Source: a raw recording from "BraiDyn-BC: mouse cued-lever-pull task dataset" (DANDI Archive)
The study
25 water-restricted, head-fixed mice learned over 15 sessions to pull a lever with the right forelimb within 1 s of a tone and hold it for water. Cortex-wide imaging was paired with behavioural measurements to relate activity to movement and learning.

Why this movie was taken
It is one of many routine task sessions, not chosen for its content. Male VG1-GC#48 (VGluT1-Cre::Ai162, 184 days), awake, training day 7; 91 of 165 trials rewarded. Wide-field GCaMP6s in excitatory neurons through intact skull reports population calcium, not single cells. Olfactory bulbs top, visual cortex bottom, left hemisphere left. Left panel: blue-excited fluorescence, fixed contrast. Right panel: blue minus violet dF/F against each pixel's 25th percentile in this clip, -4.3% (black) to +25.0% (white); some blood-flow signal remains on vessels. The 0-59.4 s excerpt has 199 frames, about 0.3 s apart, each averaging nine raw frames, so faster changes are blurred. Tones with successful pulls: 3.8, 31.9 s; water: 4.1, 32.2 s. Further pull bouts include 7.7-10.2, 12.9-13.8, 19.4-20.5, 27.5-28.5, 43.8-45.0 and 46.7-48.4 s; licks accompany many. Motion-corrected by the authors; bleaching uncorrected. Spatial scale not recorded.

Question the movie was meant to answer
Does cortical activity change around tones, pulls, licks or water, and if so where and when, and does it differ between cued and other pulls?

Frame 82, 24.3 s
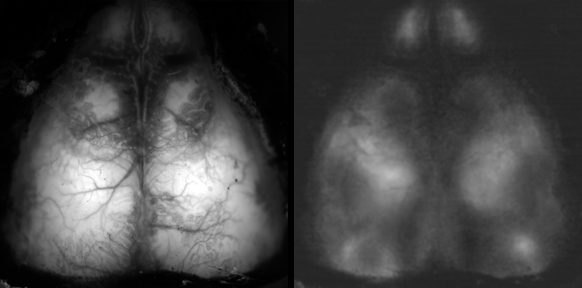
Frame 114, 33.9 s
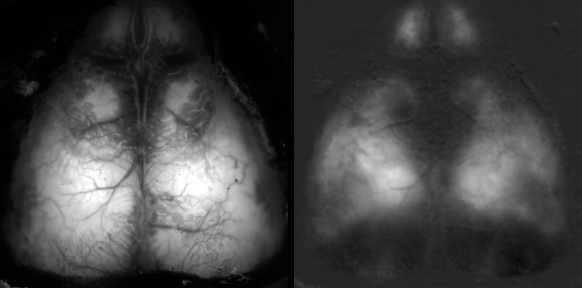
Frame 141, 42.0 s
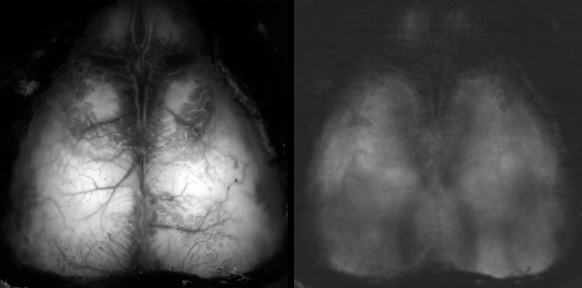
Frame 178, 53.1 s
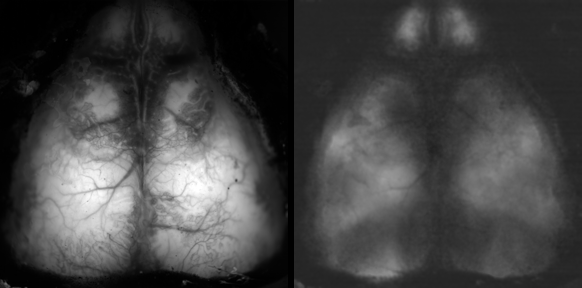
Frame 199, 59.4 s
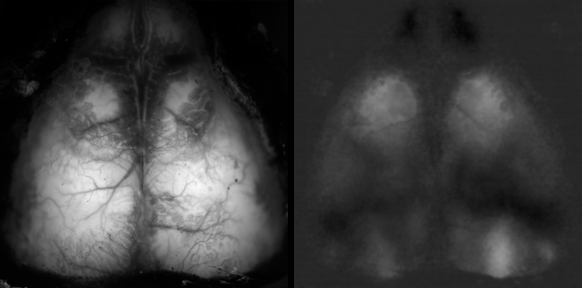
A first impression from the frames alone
Olfactory bulbs dip below reference in the quiet before pulls, then brighten after frontal cortex. Seen: both bulbs are dark at 30.3, 32.1, 50.7 and 59.4 s and slightly dark at 37.2 s, which are moments before or at the start of activation. They are bright late in cycles, for example at 1.5, 6.6, 9.9, 15.0, 33.9 and 53.1 s, when frontal cortex has faded. At 59.4 s they are dark while frontal cortex is bright. So the bulbs are not simply a scaled copy of the cortical signal. Inference: breathing may slow or pause before action and sniffing resume during or after it, or a slower vascular response may follow movement.

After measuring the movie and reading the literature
Smell centres brighten late, after each movement
When a mouse pulls a lever, the brain's smell centres usually brighten about half a second to one and a half seconds after the frontal movement areas and then sink back to a resting low; the darkness before a pull looks like that low, not a special warning dip.

The olfactory bulbs in this movie do not simply follow frontal cortex. At every frame the first reader named, measurement agrees: bulbs slightly below reference at 30.3, 32.1, 37.2, 50.7 and 59.4 s, and roughly 4 to 9% above it at the later moments. Left and right agree (r 0.97) and background is flat.

The cause could not be tested: no airflow, pupil or separate violet trace was available. What is seen is the order. In the main movie the bulbs rise after 11 of 13 isolated pulls and lag frontal cortex in 10 of 13; over six movies from four mice the counts are 51 and 50 of 60, with median lags of 0.6 to 1.4 s. Exceptions cluster in one movie (6 of 10). The order is not special to pulls: shifted traces often show it too, and the pull-specific excess reaches p<0.05 in only 3 of 6 movies. The bulbs instead follow body movement generally, delayed by 0.6 to 1.2 s (r 0.48 to 0.85). The 0.3 s frame averaging cannot create such lags.

The 'dip' is narrower than stated. Bulbs are below reference before 28 of 60 pulls, and a quarter of frames must be, because the reference is the 25th percentile. They decay for 2 to 3 s after a bout and then stay low. In 23 lever- and lick-free gaps of at least 3.6 s they fell no further in the last second before the next event (-0.07 SD, p 0.99). A weak partial correlation with time to the next event (0.21) is the only sign of anything more.

Blood flow is unlikely to be the main source: uncorrected blue fluorescence itself rises by 5.6 to 14.3% on average, and its relation to the corrected signal is like that of equally dim cortex. A small vascular share remains possible.

Faster sniffing is my preferred, untested driver. Sniff bursts raise whole-bulb calcium even in clean air (PMC3610170), and breathing quickens with locomotion (PMC6893036). Arousal is the chief rival: the source paper says the bulb trace matches pupil dilation, and its Figure 7 caption suggests the trace is plotted. What remains new is the count, the lag and the floor, a modest addition.

One loose end: in mouse GC#51 the bulbs fall slightly at 7 of 8 bout onsets, whereas in GC#48 they rise at 18 of 19. It is post hoc. The nostril keypoint or the pupil trace in the released data could help separate breathing from arousal.

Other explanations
1. Arousal/centrifugal input without a breathing change, about 23%. For: source paper says OB matches pupil dilation; cholinergic input drives basal glomerular activity (PMC13116878). Not separable here.
2. Blood flow as main source, about 10%. For: locomotion raises oxygenation in OB (PMC6893036); the lag could be vascular; a local fall in blood volume would also brighten blue. Against: size of the blue rise, slope match, midline vessel signal peaking early near +0.3 s in the main movie. The violet test could not be run directly.
3. Motion or display artefact, about 3% for the late rise; but the below-zero sign is partly set by the reference percentile.
4. Preparatory breathing pause before pulls, about 4%. Against: flat long gaps. For: the weak 0.21 partial correlation only.
5. Delayed copy of general cortical movement signal: a smoothed mix of frontal, S1 and visual gives R2 0.45-0.87. The bulb is not a scaled copy of frontal, but it is not independent of S1.

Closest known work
Nearest: PMC12307678 (opened), same data set, OB trace matching pupil dilation around pulls; left as new is only the per-pull count and lag of bulb behind frontal and the resting floor.
PMC3610170 (opened): GCaMP2 in mitral/tufted cells of awake head-restrained mice; sniff bursts raise whole-bulb fluorescence even in clean air, argued not haemodynamic. Differs: airflow measured, no lever task or cortex.
PMC6893036 (opened): head-fixed locomotion raises respiratory rate and OB oxygenation; oxygen, not calcium.
PMC13116878 (opened): awake basal glomerular activity depends on nasal airflow and cholinergic input; a resting map.
PMC7378796 (opened): odour-free sniff-locking of bulb neurons; shorter time scale.

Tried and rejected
Active pre-pull dip: not supported. An earlier slope test gave medians of -1.49, -0.95, -4.37, -1.82, +2.38 and -0.43% before pulls; it allowed licks and decay within the gap, so lever-and-lick-free gaps replaced it. Scaled copy of frontal: rejected by lags. Blood flow as main source: disfavoured, not excluded.
Results against my reading: OB did not rise after 9 of 60 pulls and did not lag frontal in 10 of 60, with rec_16130887 weak (6 of 10). Shifting both traces together, the count of OB after frontal is above chance at p<0.05 in only 3 of 6 movies (main p 0.379): the order also holds away from pulls, so the lag is not specific to pulls. In rec_16130812 frontal-to-OB correlation is only 0.25 and S1-to-OB 0.54, and frontal also activates with no pull. Body-movement r is only 0.48 in rec_16130685.
Processing: nine-frame averaging sets 0.3 s resolution, so finer lags are interpolation, but lags of 0.6 s and more cannot come from it, since all regions are averaged alike. Blue-minus-violet could add a vascular share; dim-pixel damping shrinks OB amplitude in the main movie. The 25th-percentile reference creates below-zero frames. A 59.4 s excerpt chosen without regard to content limits counts. Cued against uncued pulls: 2 cued, not tested.

